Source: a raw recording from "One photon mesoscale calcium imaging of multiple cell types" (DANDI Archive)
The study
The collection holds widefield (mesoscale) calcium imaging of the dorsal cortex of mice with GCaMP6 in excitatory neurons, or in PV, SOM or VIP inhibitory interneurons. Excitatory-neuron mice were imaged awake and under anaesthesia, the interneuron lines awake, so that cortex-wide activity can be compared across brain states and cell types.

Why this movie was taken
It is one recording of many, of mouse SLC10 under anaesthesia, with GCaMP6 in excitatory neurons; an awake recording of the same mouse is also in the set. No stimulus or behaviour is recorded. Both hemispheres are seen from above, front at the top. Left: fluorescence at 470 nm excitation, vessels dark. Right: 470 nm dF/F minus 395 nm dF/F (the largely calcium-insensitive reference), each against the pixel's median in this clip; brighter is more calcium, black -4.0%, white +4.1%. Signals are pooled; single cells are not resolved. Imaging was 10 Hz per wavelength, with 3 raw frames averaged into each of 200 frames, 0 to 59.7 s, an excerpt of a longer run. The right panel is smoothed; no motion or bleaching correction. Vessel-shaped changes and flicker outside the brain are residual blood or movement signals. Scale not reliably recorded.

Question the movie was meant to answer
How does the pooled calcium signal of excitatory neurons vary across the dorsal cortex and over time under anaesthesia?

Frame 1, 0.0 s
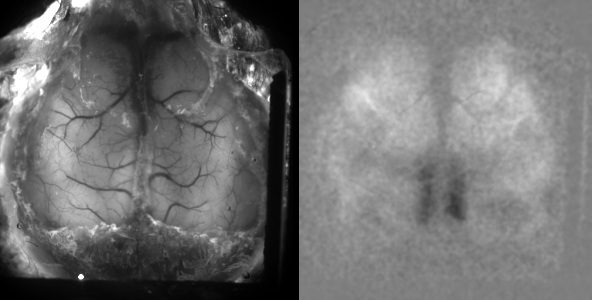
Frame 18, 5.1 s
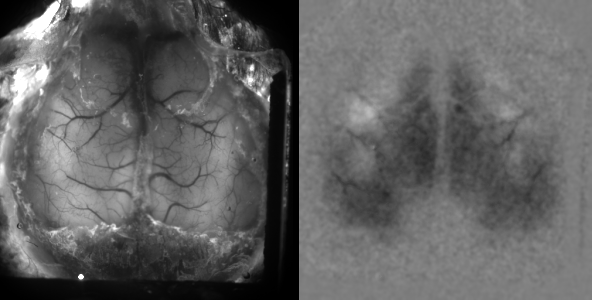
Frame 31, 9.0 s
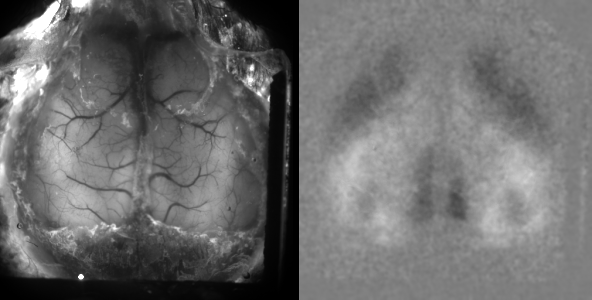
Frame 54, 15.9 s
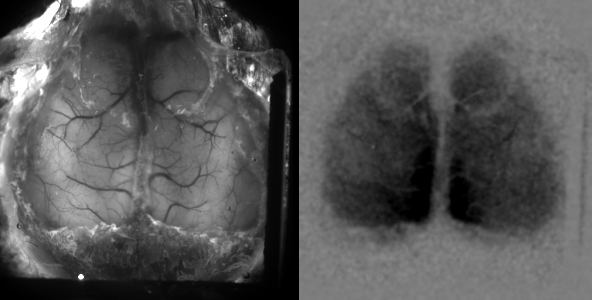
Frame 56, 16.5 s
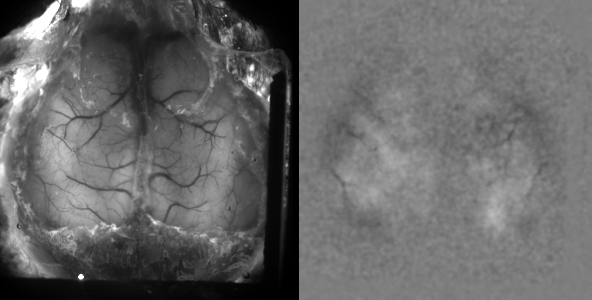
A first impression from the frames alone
Retrosplenial cortex bursts alone inside an otherwise near-global down state. Seen: from 6.0 to 6.6 s about 75-85% of cortex is low, yet retrosplenial cortex rises to about 3.3% above median. In the six global lows, the same region is usually the deepest. Established: retrosplenial cortex receives strong anterior thalamic and hippocampal-subicular input, distinct from that of sensory cortex. Inference: the burst may be driven by hippocampal or anterior thalamic output while the sensory network is down, possibly an off-period-associated hippocampal event. A lone late up state spreading within retrosplenial cortex is the simpler alternative. It is one strong event in this clip.

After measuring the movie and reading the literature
Back midline cortex active while the rest is quiet
Once in a one-minute recording of an anaesthetised mouse, a paired patch of cortex at the back of the midline was strongly active for about a second while nearly all other visible cortex was quiet; its cause could not be tested.

What could not be tested comes first: the cause. There is no hippocampal or thalamic recording and the anaesthetic is not named, so the reader's proposal of hippocampal or anterior thalamic drive stays open.

What is seen is solid. Retrosplenial cortex (RSC), along the back of the midline, rose to +3.8% left and +3.3% right while the cortex outside it averaged -1.7 to -2.1% for three frames, about 0.9 s. Motor, barrel, hindlimb and visual cortex were all low. The burst began at a small left posterior spot, filled 11% of cortex, and fell to about -4% two frames after its end at frame 24. It is present at 470 nm alone, the implied 395 nm change is flat, and there is no shift or repeated frame. Neither averaging nor the median baseline can make an opposite-sign patch; with a running baseline it remains.

It is also rare: 1 of 8 low episodes in this clip. In the other lows RSC is usually among the deepest regions, though it was less deep than the rest at frames 73, 83 and 118. SLC02 under anaesthesia has a weaker case in 1 of 6 lows, which shrinks to one frame with a running baseline; SLC06 has 0 of 6. Awake movies give single frames, not true isolation.

If lows provoked RSC bursts, the two should coincide more often than when the traces are slid past each other. They do not: 3 frames against 3.4 expected, and fewer than expected with a looser criterion. One event gives this test little power against a rare trigger. I first thought that RSC kept a faster rhythm of its own; the hindlimb area is as fast, and V1 and barrel cortex are nearly as loosely coupled. The barrel strip also stands out at frame 26 almost as strongly, though with only posterior cortex low. So regional dissociation is general here, and RSC's case is its most complete example.

The simplest reading is a local up state confined to RSC (about 70%, inferred). It fits published work: RSC components prevail in deep isoflurane (PMC11116703), anaesthetic bursts start focally and are not global (PMC7835516), and slow waves run from local to global (PMC5401891). RSC is most modulated around ripples, but cortex often leads (PMC7096182). What is left as new is one clear example of RSC alone in a near-global low, which I did not find described; the search was limited and the source paper was not found. The full run with hippocampal LFP would decide.

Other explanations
1. Hippocampal (ripple or subicular) or anterior thalamic drive during a cortical off period: about 17%, untested. For: RSC is the dorsal region most modulated around ripples, also under urethane (PMC7096182); a subiculum-RSC route is reported (PMC7181800, abstract). Against: in PMC7096182 cortex often leads ripples and most regions, not RSC alone, activate; no excess timing relation to lows here; 0.9-1.5 s is long for one ripple (established knowledge). It could also be the trigger of a local up state, so the two overlap.
2. Ketamine-like posteromedial rhythm: about 6%. For: RSC-selective 1-3 Hz rhythm (Vesuna et al., as described in PMC8686110 and PMC11116703). Against: one event, RSC peak 0.57 Hz; but the drug is unknown and 0.3 s averaging hides most of 1-3 Hz.
3. Travelling slow wave that failed to leave RSC: a sub-form of the best explanation, not separable at this frame rate.
4. Blood volume, motion or display artefact: below 2%, excluded by the 470-only trace, flat implied 395, no shift, no repeats.

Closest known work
PMC11116703 (opened; nearest): widefield calcium imaging under graded isoflurane; retrosplenial components prevail in deep anesthesia and are mutually most correlated there (0.80). Same: RSC as a module with its own time course. Differs: in deep anesthesia the RSC component follows the global average; the passages read describe no RSC-only burst in a global low. That single example is all that is left as new.
PMC7096182 (opened, passages): imaging with hippocampal LFP; RSC has the largest ripple-related activation, leading or lagging. Differs: averaged, multi-region, with LFP.
PMC7835516 (opened, passages): rat isoflurane bursts start at a variable focus and are not globally synchronous; incomplete propagation discussed. The search words found no mention of RSC.
PMC5401891 (opened, passages): slow-wave motifs, one into RSC; studies only events above 50% of cortex, so would omit an 11% event; cites a local-to-global continuum.
PMC8686110 (opened, passages): commentary on the ketamine RSC rhythm; original not opened.
PMC7181800, PMC7007963, PMC9876570: abstracts only.

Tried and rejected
Blood or 395 nm origin: burst kept in 470 alone, implied 395 flat. Motion, repeats: none. Clipping: only the peak at frame 22. Projection, averaging, excerpt: one-photon images pool depth and scattered light, so layers and exact borders are unknown, but neighbours went down, so spread from them cannot make the rise. Averaging 3 raw frames (0.3 s) can blur onset order, merge quick events and mix aliased slow waves, but cannot create a 3-frame opposite-sign patch. The median baseline shifts absolute levels; event kept with a running baseline and without the drifting end. The clip is 600 of 2,089 raw frames, so the rate is unknown.
Low-triggered bursts: no excess. RSC-specific fast schedule: rejected, hindlimb as fast. Frames 33-35, 39-40, 82, 129: RSC up with visual cortex or weakly, not alone. PV04: not usable.

